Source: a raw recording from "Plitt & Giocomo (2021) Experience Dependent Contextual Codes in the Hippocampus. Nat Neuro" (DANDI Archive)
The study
Head-fixed mice run virtual-reality tracks whose appearance can be blended between two extremes (morph 0 and 1) while hippocampal CA1 is imaged through an implanted cannula. The authors ask how prior experience shapes the way CA1 represents position and context.

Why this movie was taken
One of many sessions collected from mice with different training; not chosen for what it shows. Awake male R1 (CaMKII-cre) is in the rare morph group, trained largely on the extremes. Excitatory neurons in the pyramidal layer express GCaMP6f, brighter as calcium rises with firing. Left: fluorescence. Right: rise above each pixel's clip median divided by local noise; active cells are bright spots, fine speckle is noise. A 44.95 s excerpt, 140 frames, about 0.32 s apart (5 raw frames averaged, then smoothed over neighbours; 2x2 binned, rigidly aligned). Brief events are blurred; steady brightness is absent on the right. Scale not recorded. Both laps are morph 0: lap 46, 2.8-31.7 s; lap 47, from 34.2 s to past the end. Reward at 21.4 s (278 cm); mean speed falls to 2 cm/s at 22-24 s and peaks at 55 cm/s at 34-36 s. Licking: 0-8.1, 9.7-16.6, 17.6-23.5, 38.8-40.6, 42.2-44.8 s.

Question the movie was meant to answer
Which cells are active, when, and does their activity relate to track position, running, reward or lap?

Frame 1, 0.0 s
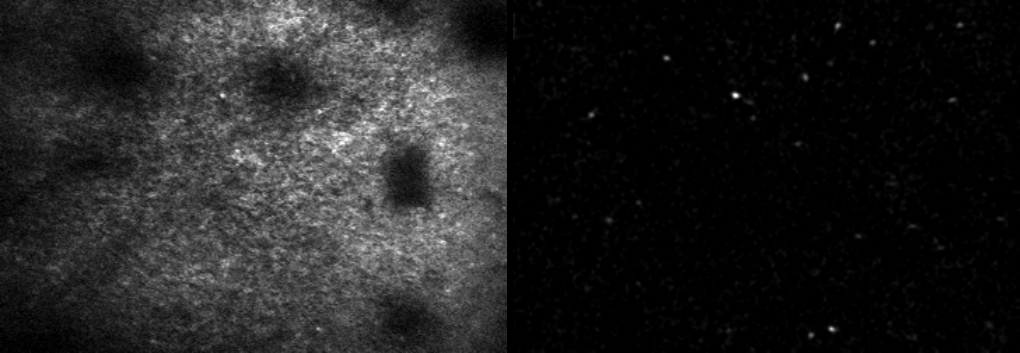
CA1 pyramidal neurons lie packed in a thin sheet. They receive input from CA3 and entorhinal cortex, while local interneurons keep most of them silent at any moment. In other work, many fire as place cells, each within a restricted stretch of track, so a run should recruit successive small groups of cells. Context can change which cells fire, or where. Here GCaMP6f reports the calcium that enters with spikes, and because its signal outlasts the spikes by hundreds of milliseconds, it marks bouts of firing rather than single action potentials. Two laps of the same morph 0 track will test whether cells repeat at the same position, or instead follow running, reward or licking.

At this moment the mouse is licking between laps, before lap 46 begins, and the population is sparsely active. One cell beside a dark patch in the upper part of the layer stands well above its own baseline and is also a bright point in raw fluorescence. A pair near the lower edge and a few scattered cells are weaker, and the enlarged region is nearly silent. The mottled resting fluorescence shows widespread indicator expression; the dark gaps are probably vessels or their shadows. One frame cannot tie these cells to licking, position or spontaneous firing.

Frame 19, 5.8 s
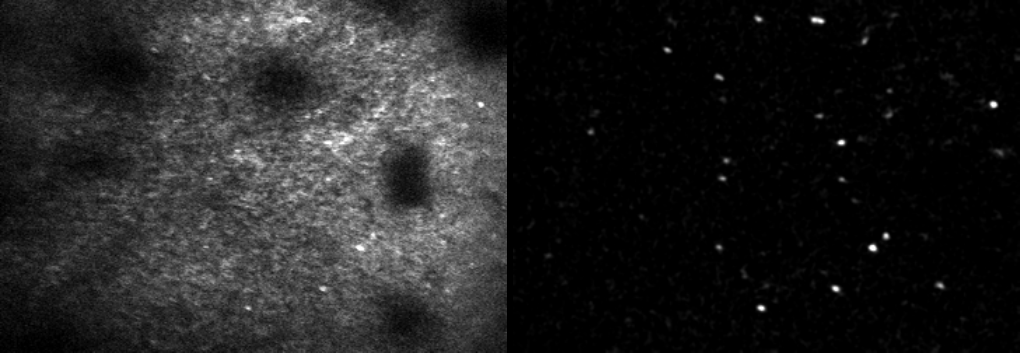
CA1 activity passes from one small set of cells to another as the mouse enters lap 46, and the number of active cells roughly doubles. The upper cell noted at the start stays active to 1.0 s and is quiet by 1.9 s. A cell between the two central dark patches is strong at 1.0 and 1.9 s. One in the lower far corner is strongest from 1.6 to 2.9 s, then declines slowly and is still visible at 4.9 s, so it probably went on firing weakly after a long burst. It rose before the lap began at 2.8 s, so lap entry did not trigger it. Scattered cells then fire singly, and by 5.8 s, near 38 cm, a larger set is active, including neighbouring cells below the vessel-like gap and a lower cell already on at 4.9 s.

Licking continues throughout, so licking alone cannot explain the turnover. Most signals last one to two seconds, as expected from brief firing bouts followed by calcium clearance and indicator decay. The recruitment does not follow speed, which falls from about 17 to 12 cm/s over this interval. The later group could be early-track place cells; lap 47 must show whether they return.

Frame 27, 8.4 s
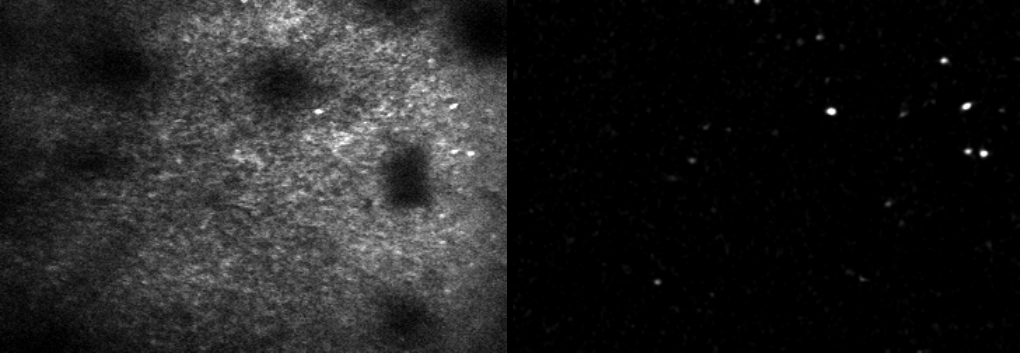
CA1 has replaced nearly its whole active set within about two and a half seconds, as expected if successive small groups fire briefly while the mouse advances through lap 46. The neighbouring pair below the vessel-like gap and the cell near the far edge are still active at 6.1 s but faint or gone by 6.8 s, a drop compatible with firing ending and GCaMP6f decaying. A middle group follows: a cell bordering that gap and another between the two upper dark patches build from 7.1 to 7.4 s and are silent by 8.1 s. Next, a cell beside the central upper patch is strong by 8.1 s, and three near the far edge rise to 8.4 s, all bright in raw fluorescence too.

Fewer cells are now active, but several respond strongly. Licking stops at 8.1 s, when this last group is already rising, so the stop probably did not start it, though it could contribute. The earlier handovers happened during continuous licking, which favours position or elapsed time; lap 47 can help separate place from chance.

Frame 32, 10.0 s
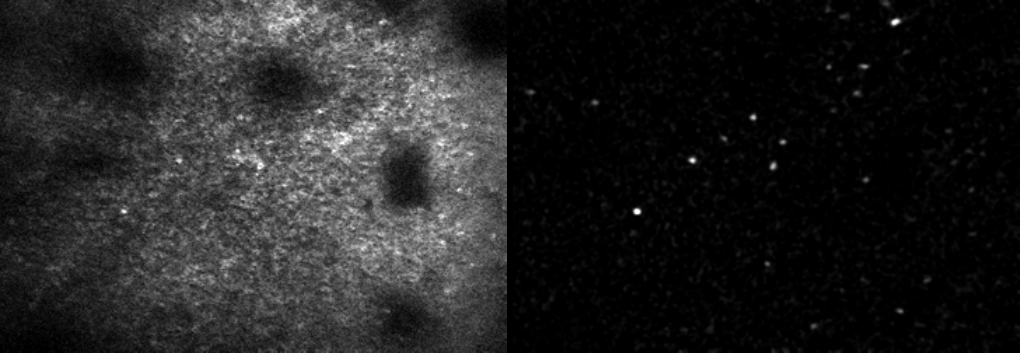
CA1 passes activity on again during the lick pause, through overlapping cell-specific bouts rather than one synchronous switch. The cell beside the central upper patch and the far-edge group are strong until 8.7 s, then fade at different rates. In the far-edge pair, the initially brighter cell is nearly gone by 9.4 s while its neighbour is still visible, so even adjacent cells probably stop firing at slightly different times. A cell between the upper patch and the far edge rises by 9.1 s and dims by 10.0 s. Two cells across the layer build from 8.7 to 9.4 s and remain active, and one near the upper margin appears at 10.0 s.

Most of these rises precede the return of licking at 9.7 s, so resumed licking did not start them; only the last could be related to it. The successors are scattered, consistent with CA1's known lack of an orderly anatomical map of place. Position and elapsed time remain unseparated until lap 47.

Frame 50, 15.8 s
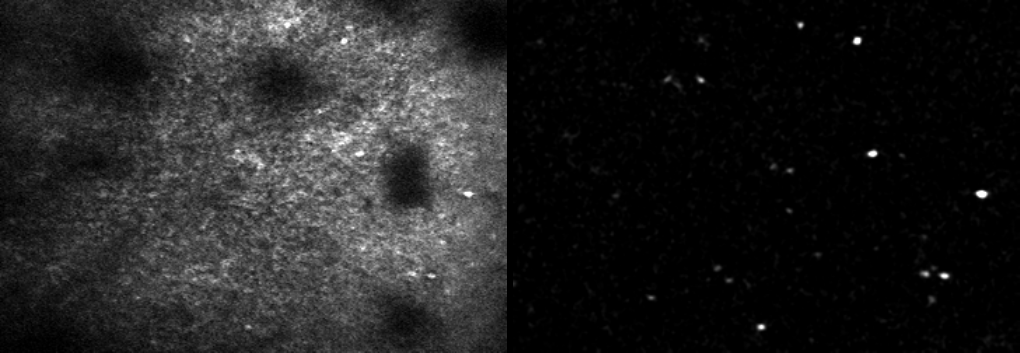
CA1 keeps handing activity to new small groups until about 13.9 s, then falls nearly silent at 14.6-15.2 s, the sparsest moment so far, and by 15.8 s a strong new set is active. The two cells dominating at 10.0 s are gone or faint by 11.0 s. An upper cell strong at 11.0 s leaves only a remnant at 12.0 s, while different, scattered cells lead at 12.0, 12.9 and 13.9 s. At 15.8 s one cell near the upper margin, one beside the central vessel-like gap, one by the far edge and a pair between the lower dark patches are bright in raw fluorescence too, and none stood out at 14.9 s.

Licking spans 9.7-16.6 s, so it explains neither lull nor rebound. Nor does a pause: the recorded speed stays near 15 cm/s as the mouse crosses about 170 cm. The resting texture is stable across the lull, which argues against a focus shift. The lull may be a stretch of track with few fields among the imaged cells, and the rebound, near 186 cm, could be overlapping place fields or a brief shared input; lap 47 should help decide.

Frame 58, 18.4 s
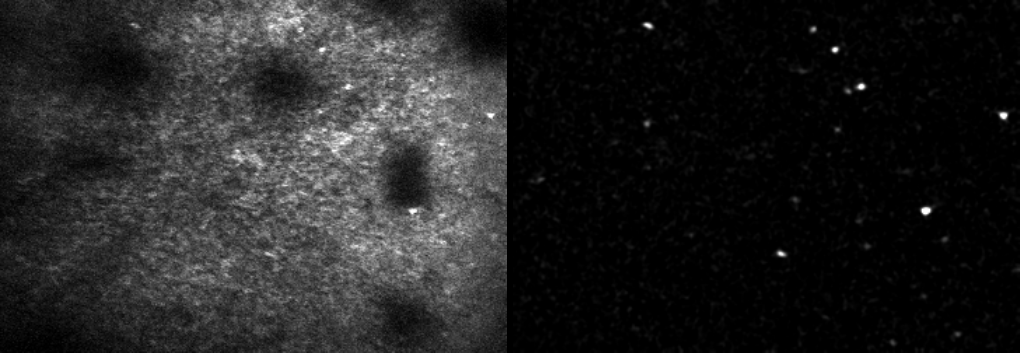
CA1 returns to staggered handover, which weakens the synchronous-burst reading of the 15.8 s rebound. Those cells do not switch off together: the one beside the vessel-like gap has dimmed by 16.2 s, the upper-margin cell by 16.8 s, and the far-edge cell stays strong to 16.2 s before fading out by 17.1 s. Close to the lower pair, a neighbour takes over, strong from 16.8 to 17.5 s and gone by 18.1 s. Across the layer, one cell leads at 16.2-16.8 s and another at 16.8-17.5 s, again with no spatial order. By 18.1 s, a cell bordering the vessel-like gap, another at the far edge and several upper cells form a new group.

The first replacements precede the lick stop at 16.6 s, and one upper cell is on by 17.5 s, before licking resumes at 17.6 s. Most of the 18.1 s group follows that resumption, so licking could contribute. With reward at 21.4 s, they may instead have place fields on the approach to it; lap 47 could test this.

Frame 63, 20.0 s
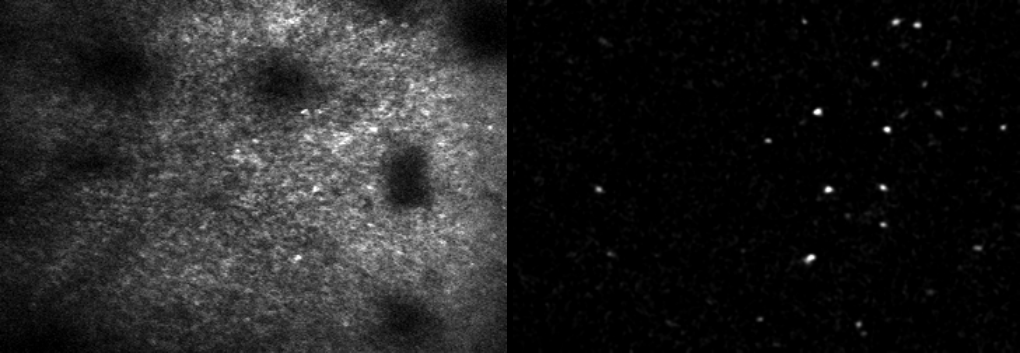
CA1 replaces the 18.1 s group cell by cell, then recruits a denser set just before reward. The cells bordering the vessel-like gap and at the far edge fade by 19.1 s, while one lower in the layer stays strong to 19.1 s and is gone by 19.7 s. A cell on the opposite side of the layer is strong at 19.1-19.4 s, and two near the gap peak about 19.4 s. One below the central upper patch and another toward the gap then build to 19.7 s and persist. At 20.0 s several more become prominent together: two near the upper margin, one beside the gap, one farther across and one next to the faded lower cell.

Licking is continuous here, so it cannot alone set the order, and reward delivery at 21.4 s cannot have triggered these cells. Place fields are known to cluster near rewards in some tasks, so the denser set could be approach-related; a brief shared burst is also possible. Lap 47 may test this if it reaches the same position.

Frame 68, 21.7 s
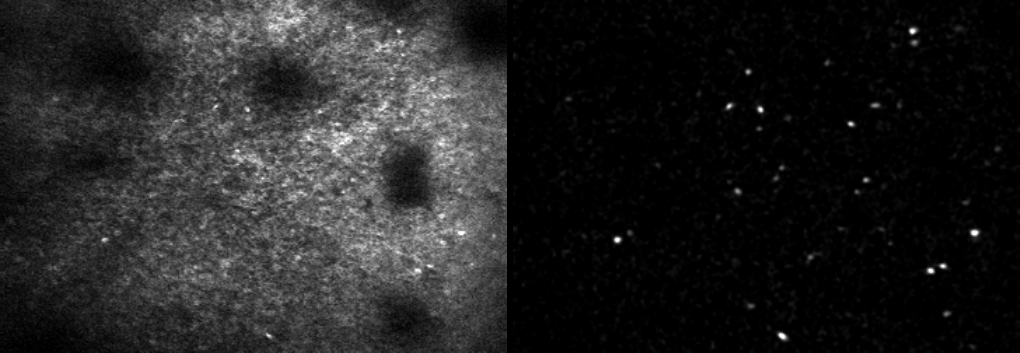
CA1 hands activity through the 20.0 s set one cell at a time, which weakens the shared-burst reading, then recruits a group within a few tenths of a second of reward. One cell below the central upper patch and another toward the vessel-like gap collapse by 20.4 s. An upper-margin cell stays strong to 20.7 s, and the lower cell is strongest at 20.4-20.7 s, then fades to a trace by 21.7 s. Neighbours take over: one beside the gap builds from 20.7 s and peaks around 21.0-21.3 s, while two lower-edge cells come on in sequence.

Across reward at 21.4 s, a new scattered group becomes strong, including a far-edge cell, a pair above the lower patch near that edge and a distant cell on the opposite side. One of the pair had already begun at 21.0 s. The other, the far-edge cell, the distant cell and two upper ones show nothing at 21.0 s, are faint at 21.3 s and strong by 21.7 s. Temporal smoothing alone would give that faint first frame, so these five could have started just after the reward. They may be reward-related cells, reward-site place cells or cells linked to slowing, since the mouse is also stopping here; their behaviour during the stop should help separate these.

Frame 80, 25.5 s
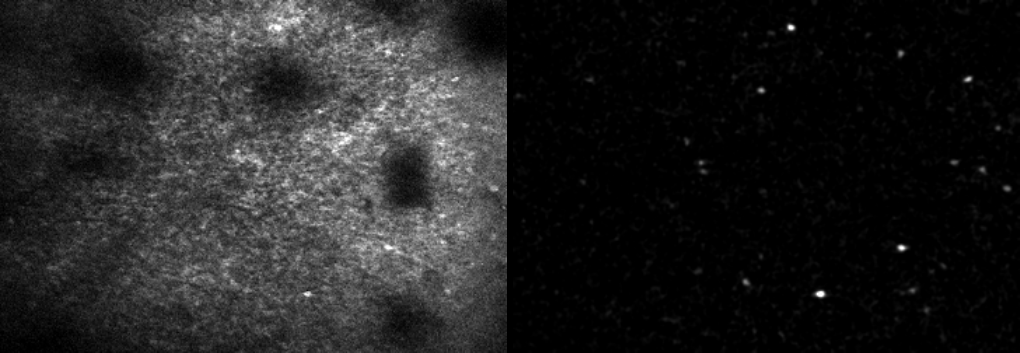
CA1 lets the reward-site group fall while the mouse is almost stopped, then reactivates part of it late in the stop. The far-edge cell, one of the pair and the distant cell are strong at 22.3 s, and most have dropped well below their peak by 23.0 s. Licking continues to 23.5 s and speed averages 2 cm/s, so neither licking nor stopping simply holds this firing on. Reward-site place cells remain possible, because place firing is known to weaken at rest; a brief reward response also fits.

The layer is now sparse, yet about a third of the cells active around reward rise a second time. An upper cell strong at 22.0 s and the far-edge cell recover together near 23.9 s, and the pair and a lower-edge cell return at 24.6-24.9 s, as the mouse is about to leave or has just set off. Such reactivation around departure from a reward site is known (PMC5697915), but the order of so few cells cannot show replay.

A different far-edge cell fires very strongly, rising between 23.3 and 23.6 s, peaking near 24.3 s and fading by 25.5 s. It probably fired a long burst, perhaps with a dendritic plateau, though lying at the field edge its shape is unreliable. By 25.5 s another scattered set is active and the mouse is running again, near 305 cm.

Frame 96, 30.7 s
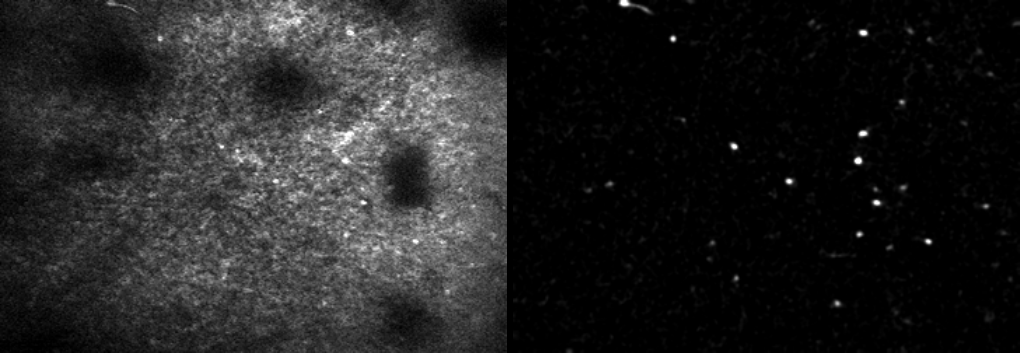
CA1 resumes its cell-by-cell handover after the reward stop, now with no licking at all, so licking is not needed for this turnover. The mouse must cover the rest of the track before lap 46 ends at 31.7 s, which fits successive place fields during renewed running, though elapsed time fits too. The two strongest cells at 25.5 s are faint or gone by 26.5 s. Different scattered cells lead at 27.2 and 28.1 s, then one between the two upper dark patches at 29.1 s. Not every bout is brief: a cell above the vessel-like gap stays weakly active from 28.1 to 29.8 s.

Activity is low at 29.8 s, but by 30.7 s a new group is strong near the gap and elsewhere, before the lap ends. A thin, curved process at the upper margin also lights up, bright in raw fluorescence. It is probably a dendrite filling with calcium during a burst or plateau, though a brief focus shift could contribute. Lap 47 must separate end-of-track fields from shared activation.

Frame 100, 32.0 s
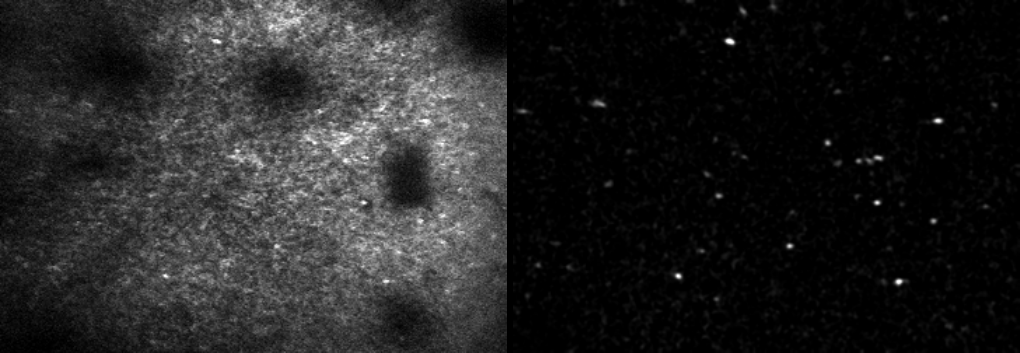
CA1 lets the end-of-track group go one cell at a time, which weakens the shared-activation reading of 30.7 s and fits overlapping end-of-track fields, though elapsed time still fits. Of two neighbours above the vessel-like gap, one is faint by 31.4 s while the other stays strong to 31.7 s. A cell bordering the gap is strongest at 31.0-31.4 s and still active at 32.0 s, so its calcium signal outlasts the lap, whether from continued firing or indicator decay. Another cell nearby joins at 31.4 s and is dimming by 32.0 s.

The thin process fades within about 0.7 s while the resting texture around it stays stable, which favours a brief dendritic calcium event over a focus shift.

At 32.0 s, after lap 46 has ended, a scattered new set is strong: one upper cell, one near the far edge and two low in the layer. Some were faintly visible at 31.7 s, so lap end need not have started them. Slight sideways smearing suggests movement, so the faint, stretched spots are less reliable.

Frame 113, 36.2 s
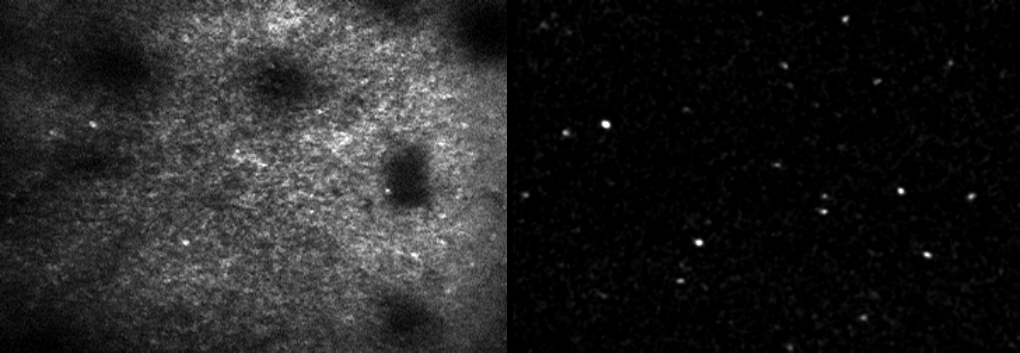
CA1 keeps changing its active cells between laps and thins out as lap 47 begins, when few cells respond strongly despite the fastest running of the clip. A cell low in the layer, already strengthening at 32.0 s, is strongest at 32.7 s. By 33.3 s a larger scattered set has joined it, including several cells above the vessel-like gap, and a thin process near the upper margin, probably a dendrite. At 34.3 s most of these are faint or gone, leaving many weak signals rather than true silence. Speed is near its peak, so fast running does not by itself strengthen firing.

A few cells now repeat. A lower-corner cell that fired between laps before lap 46 fires again before lap 47; one below the central patch and one just above centre, both on as lap 46 began, are on again around this lap entry. They fit signals tied to the between-lap interval or lap start, where position and elapsed time coincide.

New cells are strong at 34.9 s but mostly traces by 35.6 s. By 36.2 s others dominate, including one bordering the gap. The mouse has already covered about 100 cm, a stretch that took 8 s in lap 46, yet the strong cells of that stretch have not returned. None of this involves licking.

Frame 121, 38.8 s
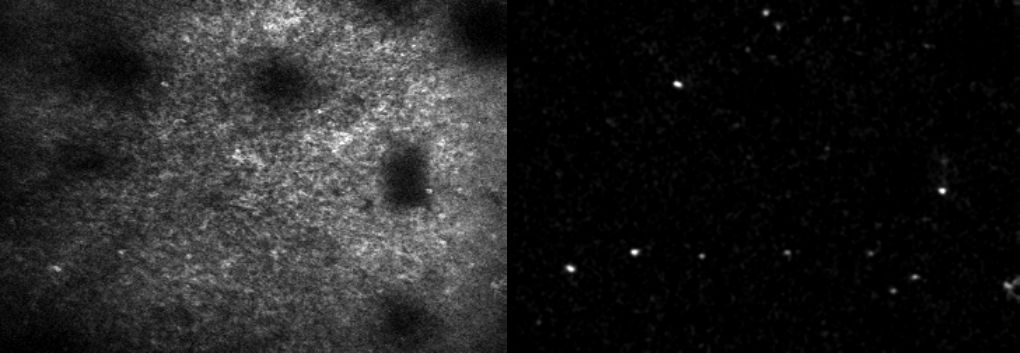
CA1 empties one active set, passes through a weak, scattered phase and recruits a new strong set, again one cell at a time. The gap-bordering cell fades first by 36.5 s, while one low in the layer is strongest then. Both it and the upper cell strong beside its fading neighbour are traces or gone by 37.2 s, as expected when firing stops and calcium clears.

A different lower cell builds from a trace at 37.5 s to strong at 38.5 s. By then a cell on the gap's far border and one between the two upper dark patches are also on; a lower-corner cell follows at 38.8 s. Licking resumes only at 38.8 s, so it did not start the main rise.

The cell between the upper patches gives one clean match to lap 46. It fired there at 16.5 s, near 195 cm and 13.7 s after lap entry, and fires now near 210 cm but only 4.6 s after entry. For this cell position fits and elapsed time does not. Its companions show no such match: the far-border cell, or an immediate neighbour, fired in lap 46 only near 385 cm.

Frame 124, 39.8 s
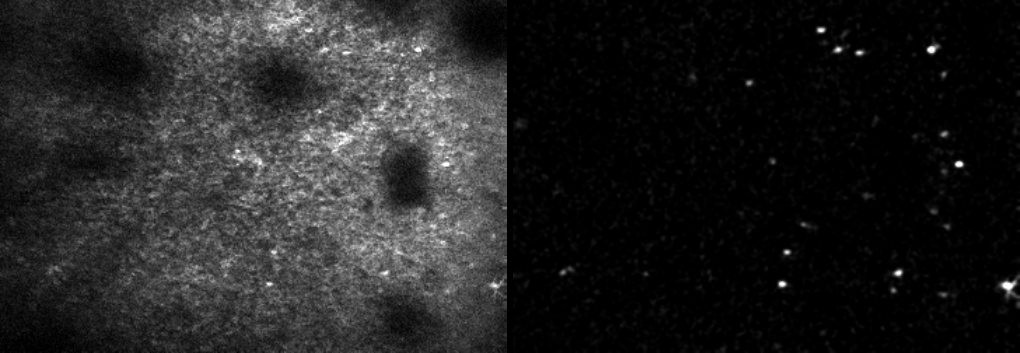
CA1 replaces the 38.8 s group in about a second and builds a larger active set in staggered order, while one far-edge neuron lights up with its branches. Several thin processes radiate from that cell; at 38.8 s they already glow while its cell body is only a third of the way to its later brightness, and by 39.8 s the body dominates. These are probably dendrites filling with calcium during a burst or plateau.

The cell between the upper patches and its low neighbour drop to traces by 39.1 s, the gap-bordering cell fades by 39.5 s, and the lower-corner cell stays strong to 39.1 s before dimming. An upper cell is on at 39.1 s and already declining at 39.8 s, as its upper neighbours and one farther across brighten. A cell just beyond the gap grows from a trace at 39.1 s to strong by 39.5 s, and two low cells strengthen more gradually.

Most of these rises follow the return of licking at 38.8 s, so licking could contribute, but their different onsets argue against one shared lick response. The mouse is near 234 cm. One of the upper neighbours may repeat from lap 46, where a cell at almost the same site fired near 217 cm; the rest of this set did not fire at this stretch then.

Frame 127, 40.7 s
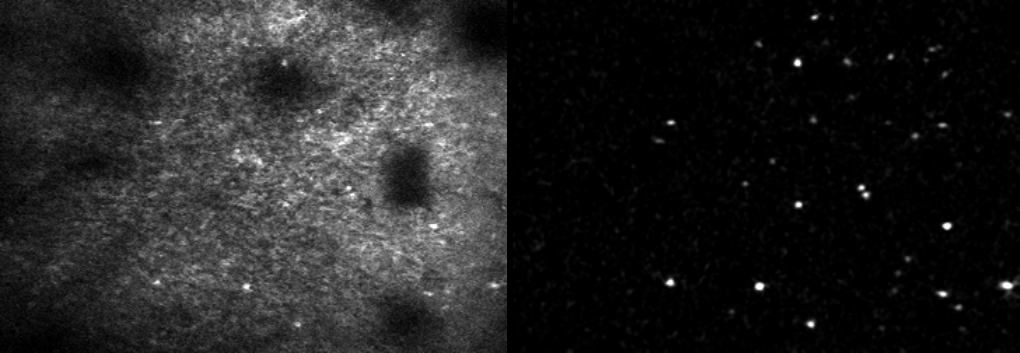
CA1 dissolves the 39.8 s set cell by cell and recruits successors while licking continues, so ongoing licking does not hold those cells active. This weakens a shared lick response, though a brief response to lick onset remains possible for some. The upper neighbours dim first, by 40.1 s; the cell just beyond the gap is nearly gone by 40.4 s, and the upper cell farther across fades more slowly. The far-edge cell stays strong throughout, probably firing longer than its neighbours.

Replacements are scattered and staggered. One cell beside the gap builds from 40.1 s and peaks at 40.4 s, and its immediate neighbour joins it only at 40.7 s. Another at the central upper patch and two low in the layer are strong by 40.4 s, before licking stops at 40.6 s, so the stop probably did not start them. Successive place fields fit, but no match to lap 46 at the same position is established.

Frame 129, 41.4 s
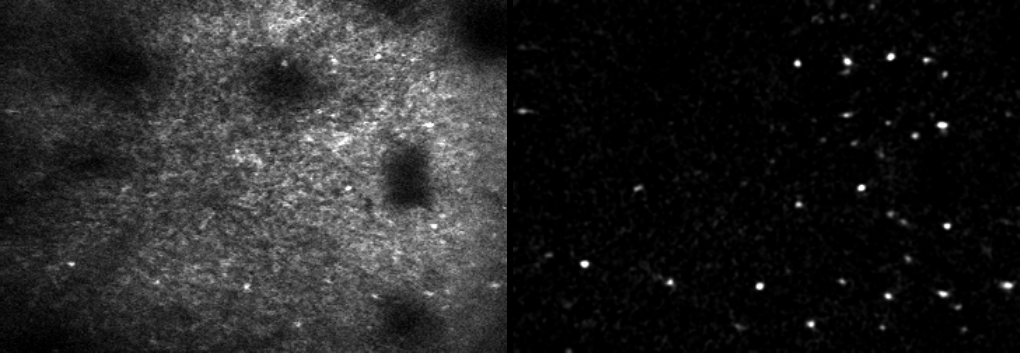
CA1 keeps some of the 40.7 s cells active while recruiting a new upper group during the lick pause, so the sets overlap and the layer reaches its densest activity so far. Of the two neighbours beside the gap, one drops to a trace by 41.1 s as the other strengthens and persists, so even touching cells keep separate firing bouts. The cell at the central upper patch and three low cells stay on. The cell farther from the gap, the far-edge cell and several low ones weaken gradually by 41.4 s, as expected when firing falls off and calcium clears.

Two upper cells and one above the gap, faint at 40.7 s, are strong by 41.1 s. A cell toward the lower corner opposite the far edge grows from almost nothing to strong by 41.4 s. These rises follow the lick stop at 40.6 s, so they need no ongoing licking, though the stop could contribute. The mouse is moving slowly, about 16 cm/s, between roughly 247 and 254 cm, approaching the place where lap 46 was rewarded. The layer also grew denser on this approach in lap 46, but with other cells, so the shared feature is how many fire rather than which.

